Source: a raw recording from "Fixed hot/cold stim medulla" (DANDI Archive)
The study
The authors image calcium in live larval zebrafish by two-photon microscopy while the water flowing past is warmed and cooled, to ask how neurons of the medulla represent hot and cold. Optical planes were recorded one after another, each during its own run of the same roughly 18 min temperature sequence.

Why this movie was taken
It samples one plane aimed at the medulla (hindbrain; neighbouring regions may be included) in a 7-day-old nac -/-; Elavl3-H2B:GCaMP6s larva. The indicator is in neuronal nuclei: each small spot is a nucleus, brighter when its neuron is active. One grey panel, 0-1068 s, 171 frames, each a 6.3 s average, so fast events are blurred; 0.893 µm per pixel; fixed contrast; no motion or bleaching correction; speckle is photon noise, focus may drift, orientation may be rotated or mirrored. Approximate temperatures (°C): 24.8 at start; 18.4 at 76 s; 25.7 at 102 s; 24.2 at 135 s; 31.8 at 159 s; 28.8 at 192 s; 34.9 at 220 s; 32.6 at 249-320 s; 18.0 at 410-495 s; 25.4 at 536-625 s; 33.5 at 663 s; 32.2 at 740 s; about 25 at 805-863 s; 18 at 918-969 s; 30 at 1002-1017 s; 25.4 at 1049 s; 32.2 at end.

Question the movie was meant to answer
Do nuclei in this plane change brightness with water temperature or its changes, and if so which, where and when?

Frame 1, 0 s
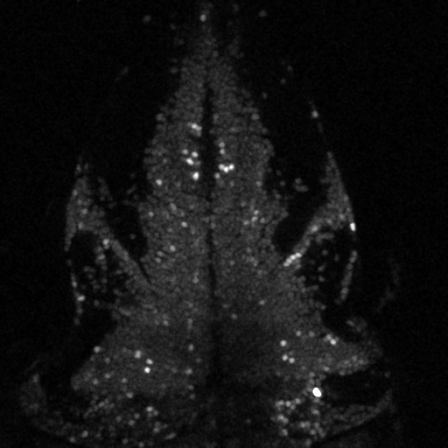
The hindbrain of this larva is a paired sheet of neurons on either side of the midline, probably with the spinal cord beyond its tapering end and more rostral brain toward the broad end. Outlying strips and islands of labelled nuclei flank it and may include cranial sensory ganglia around the ears, though anatomy alone does not settle this. In larval fish, trigeminal and other somatosensory neurons detect warming and cooling of the skin and pass the signal to the hindbrain, where medullary circuits turn it into changes in swimming. Spiking lets calcium into the neuron, and the nuclear GCaMP6s reports it with a delay and a decay of seconds, so brightness follows recent activity rather than single spikes. The coming temperature steps and plateaus can separate neurons that follow absolute temperature from those that follow warming or cooling.

At about 24.8 °C, most medullary nuclei are uniformly dim, so most neurons appear to be at low activity. A minority are already bright: groups on both sides of the midline in the caudal medulla, and scattered cells in the rostral lateral hindbrain. These may be tonically active, but differing indicator expression could look the same. One frame cannot show any temperature response.

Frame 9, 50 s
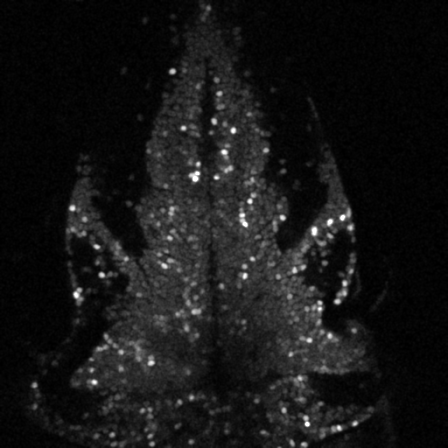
Neurons on both sides of the hindbrain are being recruited as the water cools toward the 18.4 °C reached at 76 s. From 19 to 31 s activity is fairly steady. Steep cooling starts near 27 s, and by 38 s, with the water near 23 °C, more nuclei are bright. By 44 s nuclei along the rostrolateral hindbrain margin and in the flanking strips brighten, and by 50 s more have joined on both sides, including a paramedian cluster in the rostral hindbrain. Most surrounding nuclei stay dim, which argues for calcium entry into selected neurons rather than a general optical change.

Cold-sensitive afferents driving medullary targets would fit this onset about 10 s into the cooling, but arousal or attempted swimming could recruit the same cells. Repeated cooling will test this.

Comparison with 0 s is unsafe, because the first frame shows a neighbouring depth and the focal plane settles by about 13 s. Some cells I called possibly tonic have probably just left the plane, although caudal paramedian nuclei stay bright from 6 s onward.

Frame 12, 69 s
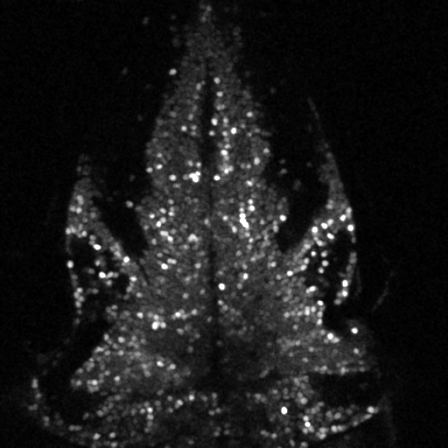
The cooling now recruits the hindbrain far more broadly, in two phases. From 57 to 63 s the active set grows only slowly: a rostral paramedian nucleus beside the midline and a small rostrolateral group on the opposite side brighten step by step. Then, within one frame at 69 s, many neurons light up together along both sides of the medulla, in the rostral lateral hindbrain and in the flanking islands, as the water nears 18.4 °C.

Such near-simultaneous, bilateral onset suggests a shared drive, perhaps cold-activated sensory input crossing a threshold, or a bout of arousal or attempted swimming triggered by the cold. Cooling also slightly brightens many fluorophores, but that would lift all nuclei, whereas most medullary neurons remain dim between bright ones.

Not every early responder keeps firing: part of the rostral paramedian cluster seen at 50 s has faded by 57 s, so its activity was brief and may not be tied to cooling. Rewarming will show whether the newly recruited cells follow cold itself.

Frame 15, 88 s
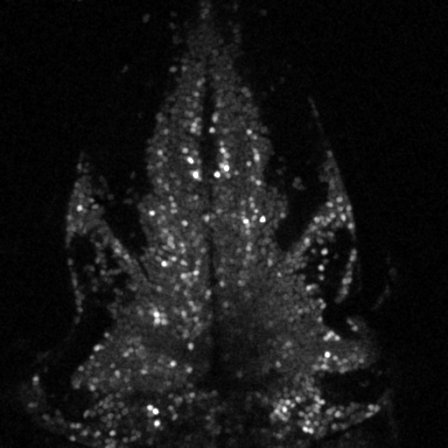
The cold-recruited population holds its activity through the coldest point and then appears to quieten as the water starts back toward 25.7 °C. From 69 to 75 s nearly the same nuclei stay bright on both sides. At 82 s lateral neurons and those in one flanking island begin to dim, and by 88 s the fall is widespread along the rostrolateral hindbrain and the flanking strips. Loss of cold-driven input, with calcium clearing over seconds, would produce this.

The response is not a uniform decay, however. Paramedian neurons on one side of the rostral hindbrain brighten at 82 s and partly persist, caudal paramedian cells stay bright, and a cluster in the more rostral brain appears at 88 s. These could be warming-sensitive or motor-related neurons.

Tissue margins also change at 82–88 s, so the optical plane has probably shifted; some losses and gains may be cells leaving or entering focus. The next cooling is needed to separate these explanations.

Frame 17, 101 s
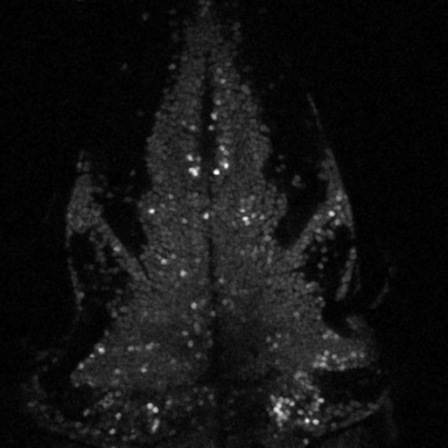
The cold-recruited population largely falls silent as the water returns to about 25.7 °C, near its starting temperature. Neurons through the rostral and lateral hindbrain and the flanking strips dim by 94 s and continue down by 101 s. A decline over several seconds fits loss of cold-driven input followed by calcium clearance and indicator decay. Resting nuclei remain well resolved and some bright neighbours persist, so defocus alone is a poor explanation, though small plane shifts may still affect single cells.

The bright rostral hindbrain cluster seen on one side at 88 s is nearly gone by 101 s, which weakens my suggestion of a sustained warming response there. Caudal paramedian neurons on both sides stay active, so their activity is not simply tied to cold and may be tonic. A cluster on one side of the more rostral brain also persists as its surroundings fade, making it a candidate for warming-related or temperature-independent firing. An arousal or swimming episode ending could equally quiet the rest.

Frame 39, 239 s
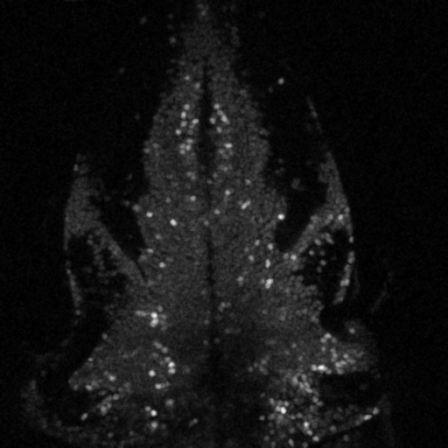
Warming recruits a different medullary population from the one active in cooler water. In the caudal medulla, a bilateral paramedian group brightens from 157 s and peaks at 170 s, after the 31.8 °C peak, is dark by 182-188 s as the water cools to 28.8 °C, and is back by 207 s. More rostral neighbours behave oppositely: bright through 151 s, dim from 163 s and hardly recovering by 201 s. Frames taken at about the same depth (151, 163 and 207 s) show both halves of this swap, so it is neuronal. This corrects my suggestion of tonic firing: the neighbours are probably suppressed by warmth, through inhibition or loss of cool-driven input.

At the 34.9 °C peak hindbrain neurons then fire a widespread burst. Bright nuclei in the caudal medulla double between 214 and 220 s and most lateral cells subside by 239 s. The same burst marks the heat peak in the runs of both neighbouring planes of this fish, so strong heat reliably evokes it, directly or through attempted swimming.

The imaged depth moves about one plane at 214-232 s, so burst cells cannot be matched to earlier ones. It had moved the other way at 126-138 s; the rostral-brain cluster seen at 101 s is still dim at 151 s, with the depth restored, so it was not persistent.

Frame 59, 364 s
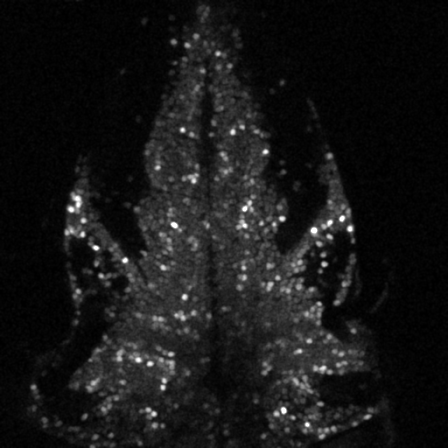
Hindbrain neurons adapt to steady heat, apart from one brief burst, then are recruited broadly as cooling begins. At 251 s, with the water near 32.6 °C and no longer falling, bright nuclei in the medulla on both sides increase for about one frame and subside by 270 s. Nothing in the temperature explains it, so arousal or attempted swimming is likely. The caudal paramedian group is silent by 258 s, although this is hotter than the first peak after which it lit. Part of that drop is a returning focal plane, but the group is still silent at 295 s, when the depth matches, so it probably signals warming rather than sustained warmth. A few neurons stay bright, including a lateral pair on one side with a partner across the midline; the pair is on from 239 s and begins to weaken only at 358-364 s, with the water near 26 °C, which makes it a candidate for sustained warmth.

Around 320 s, lateral hindbrain neurons on both sides brighten again. As the water leaves the plateau for 18 °C, cells in one flanking island light up strongly by 346 s, and by 364 s both islands, the caudal medulla and the rostral hindbrain are active. This repeats the first cooling response. Depth hardly changes until then, so the staggered onset reflects cooling or cold drive, perhaps through sensory ganglia.

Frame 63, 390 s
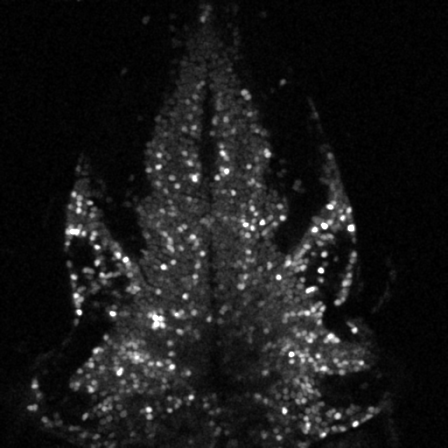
Cooling toward 18 °C is recruiting the hindbrain in steps rather than all at once, which suggests that neurons have different thresholds or integrate the falling temperature over time. At 371 s the change is small, with single neurons added along one rostrolateral margin. By 377 s a compact cluster on the opposite side of the rostral hindbrain begins to light up, and by 383-390 s it is among the brightest groups. More neurons in both flanking islands and the rostrolateral hindbrain join over the same period. Their rise while the water is still cooling fits convergent sensory drive, though attempted swimming remains possible.

The caudal medulla changes membership: paramedian neurons on both sides brighten by 383 s, while several cells active at 364 s, including those near the caudal taper, fade. Cooling-onset responses could be giving way to colder-range responses, but the joint loss at the taper between 377 and 383 s points to a plane shift there. The rostral cluster started earlier, so that shift alone does not explain it.

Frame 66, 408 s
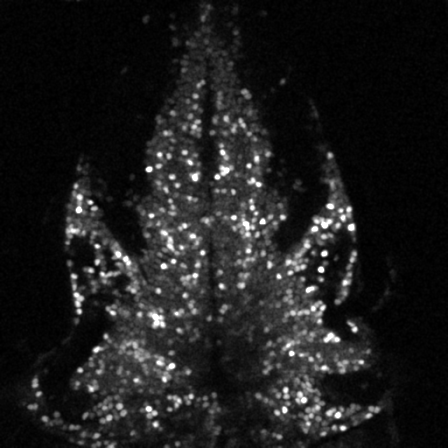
Hindbrain recruitment becomes widespread as the water reaches its coldest range, near 18 °C, with neurons accumulating over seconds rather than switching on together. At 396 s little changes beyond a few additions. By 402 s a paramedian neuron and a small group across the midline in the rostral hindbrain have brightened and cells in the more rostral brain strengthen; at 408 s many more medullary neurons are bright on both sides. The compact rostrolateral cluster stays active throughout, so its response outlasts the start of cooling by at least 25 s.

This graded build-up fits cold-driven input reaching neurons with different thresholds, or slow integration and calcium accumulation. It contrasts with the abrupt recruitment at 69 s, which may have included an arousal or motor component.

Nuclei near the caudal taper reappear at 408 s, dim ones included, so a returning focal plane probably explains part of the gain there. The coming 18 °C plateau can separate sustained cold responses from cooling responses.

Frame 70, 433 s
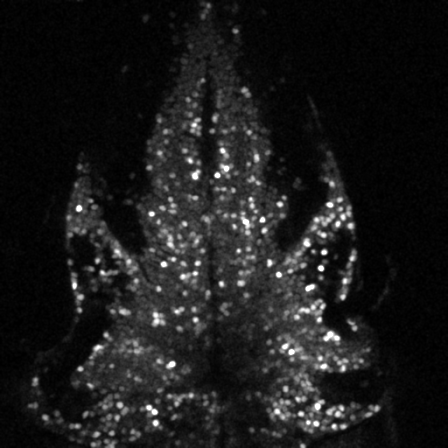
Hindbrain neurons are adapting as the water holds near 18 °C: the widespread response to cooling shrinks to a smaller, sustained set. The active population is nearly unchanged at 415 s, then thins from 421 s and more clearly by 427-433 s, with losses in the medulla on both sides, one flanking island and the rostrolateral hindbrain on that same side. Even the compact rostrolateral cluster is dimmer by 433 s, so its activity is long-lasting but not steady. Receptor or synaptic adaptation, or growing inhibition, could produce this, as could the end of arousal.

Paramedian medullary neurons on both sides, scattered rostral cells and many cells in the opposite island stay bright, making them candidates for sustained cold coding. A small rostrolateral pair on that side even strengthens at 427-433 s, arguing against uniform bleaching or decay.

The one-sided losses, and nuclei appearing more densely in the opposite rostral brain, suggest that a shift or tilt of the plane contributes.

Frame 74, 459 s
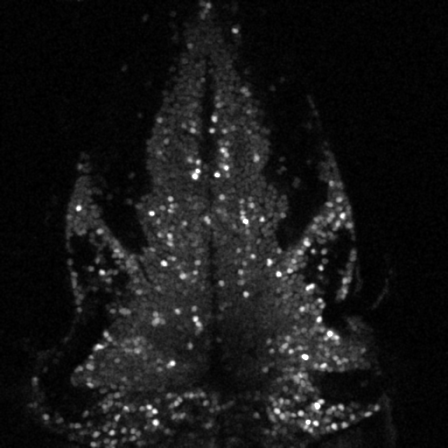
Neurons across the hindbrain keep adapting while the water stays near 18 °C. Activity declines gradually through 459 s in the medulla, a compact rostral hindbrain cluster and both flanking islands. Including the earlier thinning, this takes almost 40 s, probably longer than nuclear calcium clearance and indicator decay alone, so firing itself is probably weakening. The losses are now bilateral and resting nuclei remain visible, making a tilt of the plane a less likely main cause.

The island I proposed for sustained cold coding is dimming too, so many of its cells probably adapt more slowly rather than signal cold steadily. Caudal paramedian neurons on both sides, and scattered rostral cells, remain stronger candidates.

A few neurons run against the trend: two adjacent paramedian rostral cells brighten from 440 s, a nearby cell across the midline by 446 s, and a rostrolateral cell on that same side through 459 s. Delayed cold integration, release from inhibition or spontaneous firing could explain them, and bleaching alone cannot.

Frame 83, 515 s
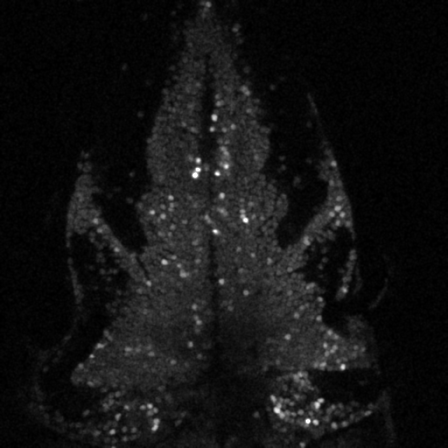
Rewarming switches off much of what remained of the cold-driven hindbrain activity. While the water stays near 18 °C, neurons thin out slowly through 490-496 s. Once it starts toward 25.4 °C, the medulla, rostrolateral hindbrain and flanking islands dim widely between 503 and 515 s, probably as cold-driven input is withdrawn and nuclear calcium clears. Two kinds of cell stand out: a paramedian chain in the rostral hindbrain holds through 503 s and then fades, as expected of sustained cold coding, and a rostrolateral pair brightens only from 477-484 s, more than a minute into the cold, then dims on rewarming.

Caudal paramedian neurons stay bright on both sides, which fits firing in cool water that warmth suppresses better than the sustained cold coding I proposed. A midline cell that appears at 496 s and is brighter by 515 s may respond to warming.

The imaged depth stays nearly constant from 465 to 515 s, so these losses, including those in the rostral brain, are changes in neuronal activity rather than nuclei leaving the plane.

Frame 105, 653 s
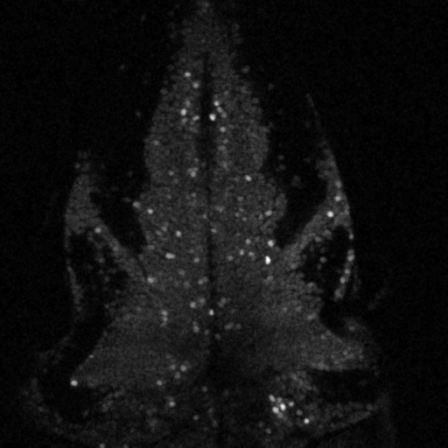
Warming again swaps one caudal medullary population for another. By 647-653 s, as the water climbs toward 33.5 °C, a paramedian group near the caudal taper lights up on both sides, while its slightly more rostral neighbours, bright at 609-622 s, fall dim. The cool-linked cells already begin to dim at 635 s, near 28 °C. This third repeat again holds between frames of nearly equal depth, which strengthens opposite warming and cool-linked responses, perhaps sharpened by inhibition between the two. A midline neuron farther rostral, bright for most of the mild plateau, also dims, whereas rostral paramedian cells, a few lateral hindbrain cells and a compact cluster on one side of the more rostral brain brighten.

Before this, near 25 °C, the remaining cold-driven activity in the rostral brain and flanking islands mostly subsides by 540 s, leaving sparse firing. The membership of this sparse set cannot be followed, because from 547 to 597 s the image shows a neighbouring depth, about one plane away. The cool-linked caudal cells therefore seem to dim at 559-584 s and recover at 609 s mainly because they leave the plane and return; they need not have changed their firing.

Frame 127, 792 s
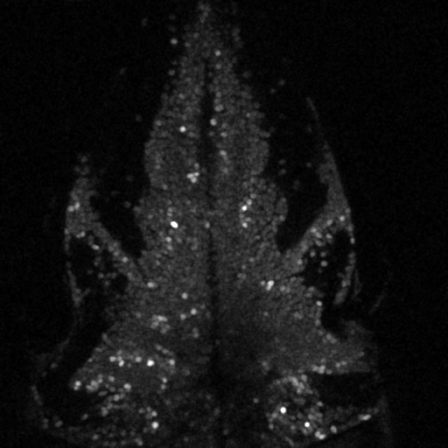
The medulla's warming response fades during the warm plateau, and the return toward 25 °C begins to recruit cooling-linked cells. Caudal paramedian neurons are active through 685 s, thin by 697-722 s and are largely gone at 792 s, while a slightly more rostral cell on one side is bright. Depth moves about one plane at 660-678 s, so the cells lit at the hottest point may partly be different ones, but the group is dimmer at 697 s than at 647 s, which fits a response to warming that adapts.

Other neurons act later. A compact rostral hindbrain cluster, beside but apparently distinct from the one driven by cold, flares at 691-703 s and fades by 722 s, too brief to encode steady heat. A lateral pair, with a cell at the matching level across the midline, is still dark at 691 s, brightens from about 709 s and stays on to 766 s; the pair outlasts its partner at 792 s. This delayed, lasting activity suits sustained warmth, as I proposed for a lateral pair on the earlier plateau.

By 792 s, more nuclei brighten in both flanking islands and a lateral medullary group, probably through renewed cooling-driven input. Cells in one side of the rostral brain light up from 722-748 s onward, beginning before cooling.

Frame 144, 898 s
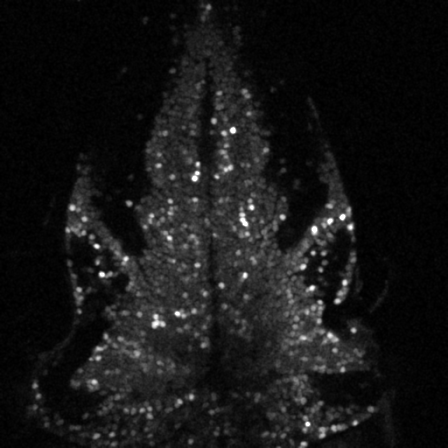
A third large cooling recruits the hindbrain again, after cool-linked neurons recover from warmth. By 810 s, as water returns to about 25 °C, the lateral pair falls silent, which strengthens the case that it signals sustained warmth. Caudal paramedian neurons brighten on both sides by 810-829 s and stay bright, consistent with release from suppression. Elsewhere activity subsides to sparse firing by 842 s, including much of the rostral brain.

Recruitment is then staggered. Cells in one flanking island begin brightening by 861 s, near the end of the plateau, and are intense at 880 s, when a one-sided rostral paramedian chain also flares. By 898 s that chain has largely faded while a compact rostrolateral cluster, both islands and medullary neurons on both sides are bright. Early cooling-rate responses may thus precede colder-range ones; the paramedian burst at 50 s, which I doubted was tied to cooling, now looks more likely cooling-related. Rostral margins change too, so a plane shift contributes there.

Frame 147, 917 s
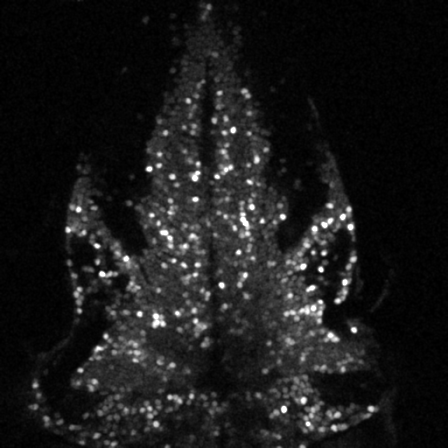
The third large cooling recruits the hindbrain widely and still increasingly as the water nears 18 °C, with neurons joining over about 20 s rather than all at once. At 905 s the additions are mainly rostrolateral hindbrain cells on one side. By 911 s many medullary neurons on both sides have brightened, and by 917 s more join there, in the rostral hindbrain and in the flanking islands. The compact rostrolateral cluster was already bright at 898 s and stays so, repeating its early, long-lasting place in the sequence at 377–408 s. This reproducible order supports cold-driven input reaching neurons with different thresholds or slow integration, and makes a chance swimming bout less likely as the main cause, although cold-evoked motor activity could still contribute.

Recruitment remains selective: most neurons toward the caudal taper and many between the bright cells stay dim. One neuron in the more rostral brain rises strongly by 911 s, but many nuclei around it also become clearer, so a plane shift probably adds to the gain there.

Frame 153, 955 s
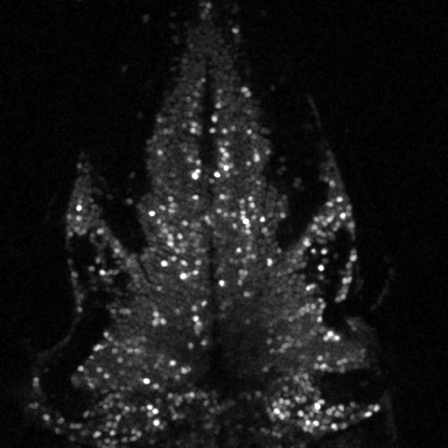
Hindbrain neurons reach their widest cold recruitment only after the water has arrived near 18 °C, then adapt while it holds there, so the third large cooling repeats the sequence of the long cold plateau: broad recruitment, then a smaller sustained set. More medullary and rostral-brain nuclei join up to 924-936 s, about a fifth more than at 917 s, as expected if input or nuclear calcium lags the water by several seconds. Activity then thins on both sides of the medulla from 942 s. By 955 s a rostrolateral row, the compact cluster opposite it and many cells in both flanking islands are dimmer. Because the water is no longer cooling, weakening receptor or synaptic drive, or growing inhibition, probably contributes.

Caudal paramedian neurons on both sides and a rostral cell beside the midline remain bright, consistent with firing that persists in the cold. A few neurons rise late: a rostral paramedian cell from about 936-942 s, a lateral medullary cell by 942 s and a rostrolateral cell by 949 s. Such delayed responses, also seen on the earlier plateau, argue against bleaching alone.

Denser nuclei on one side of the rostral brain probably reflect a small recurring plane shift, which could also hide some neurons elsewhere.

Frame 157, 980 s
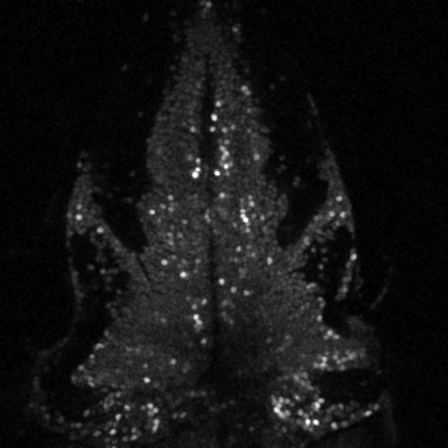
Rewarming is shutting down much of the remaining cold-driven hindbrain activity, after a last stretch of slow adaptation. While the water stays near 18 °C, neurons in the flanking islands and medulla thin gradually through 967 s. The losses then spread: lateral hindbrain cells dim by 974 s, and by 980 s many medullary cells on both sides have followed. The faster fall fits withdrawal of cold-driven input as the water starts toward 30 °C, as in the two earlier rewarmings, with nuclear calcium clearing over seconds.

Caudal paramedian neurons and a rostral paramedian chain stay bright on both early and late frames. The caudal cells should dim only with further heating if warmth suppresses them.

A cell near the midline brightens at 980 s, and a compact cluster in the rostral brain strengthens, both possibly warming-related; a similar cluster brightened during earlier warming. Resting nuclei at the rostral margins also change, however, so a plane shift probably contributes there.

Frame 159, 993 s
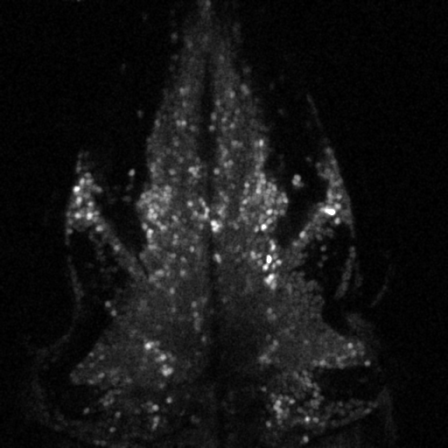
Rapid warming toward 30 °C first silences most of the remaining cold-driven neurons, then hindbrain neurons fire an abrupt, widespread burst. At 986 s activity is sparse, though caudal paramedian cells hold on both sides. By 993 s, within one frame, dense lateral medullary groups light up on both sides, with cells at the midline, a very bright lateral cluster on one side and the dense strips of both flanking islands.

Heat alone explains this poorly, because the water is only near 27 °C. About a third of the burst cells also fired in the brief burst at 251 s, when temperature was steady, far above chance overlap. In neighbouring planes of this fish a similar burst came at this moment in one run but hardly in the other, and bursts also came in steady or cooling water. Arousal or attempted swimming, perhaps triggered by fast warming, is therefore likely.

The islands hold at least two populations: the loosely scattered nuclei, strong in every large cooling, stay dark here and look cold-selective, whereas the dense strips join both events.

The caudal paramedian cells now fade, as warmth suppression predicts, although the tissue has slid about 2 µm and resting nuclei blur. The rostral-brain cluster I thought warming-related dims, weakening that idea.

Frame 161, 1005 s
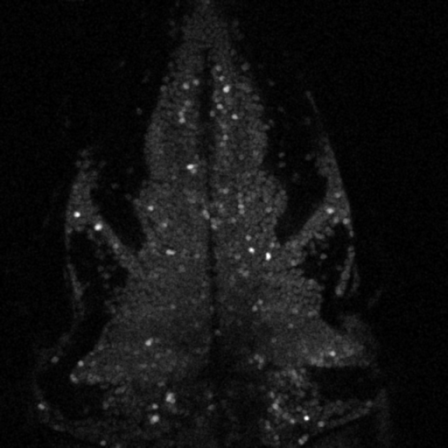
The broad burst collapses as warming stops near 30 °C, leaving a sparse set of active neurons. At 999 s the lateral medullary groups, midline cells and the dense strips of both flanking islands are still bright, though generally weaker. By 1005 s nearly all are dim, and fewer than half as many nuclei are bright. Loss of warming-rate input, or the end of an attempted-swimming or arousal episode, could cause this. The drop is steep for nuclear GCaMP6s, and dim resting nuclei sharpen along the whole hindbrain as it happens, so a moving plane probably speeds the apparent fall.

A few caudal paramedian neurons near the taper are visible on both sides at 999-1005 s, in the territory of the earlier warming group, though they cannot be shown to be the same cells. Their cool-linked neighbours are mostly dim.

Two lateral medullary cells on one side and one across the midline also stay bright. They lie farther caudal than the lateral pair I proposed for sustained warmth, and only one of them was bright on the previous warm plateau. That pair lit with the burst and is dark at 1005 s, so warmth near 30 °C has not yet engaged it.

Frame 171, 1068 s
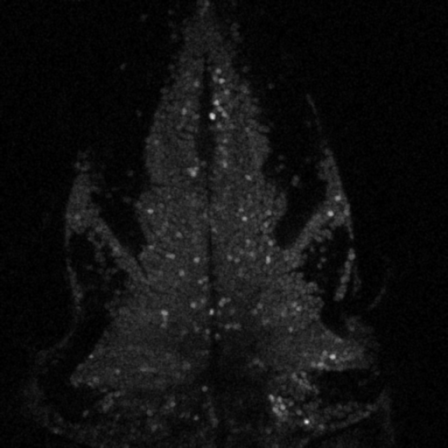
Hindbrain neurons remain sparsely active while the water cools mildly from 30 °C to about 25 °C, then warms to 32.2 °C, and much of the apparent exchange of cells comes from a moving focal plane. From 1024 to 1049 s the image shows a neighbouring depth; at 1062 s it is back, and by 1068 s it has moved past toward the opposite side. The lateral pair I linked to sustained warmth stays dark at 1005-1018 s, before this shift, so 15-20 s near 30 °C does not engage it; it may need hotter water or longer warmth. Of the other lateral cells bright at 1018 s, one is still bright at 1049 s, so it does not simply report warmth.

At the shifted depth, rostrolateral cells brighten on one side at 1037 s and on both by 1049-1055 s, probably through cooling-driven input. The flanking islands stay mostly quiet, which may mean their broad recruitment needs colder or larger cooling.

At 1062 s, with depth restored, the cool-linked caudal cells are dim, and a paramedian cell near the taper brightens into 1068 s, mainly on one side; neurons beside the rostral midline light up on both. These fit earlier warmings, but the plane is moving.

Across the movie, nuclei do follow temperature change, mostly transiently; fewer follow sustained warmth or cold.

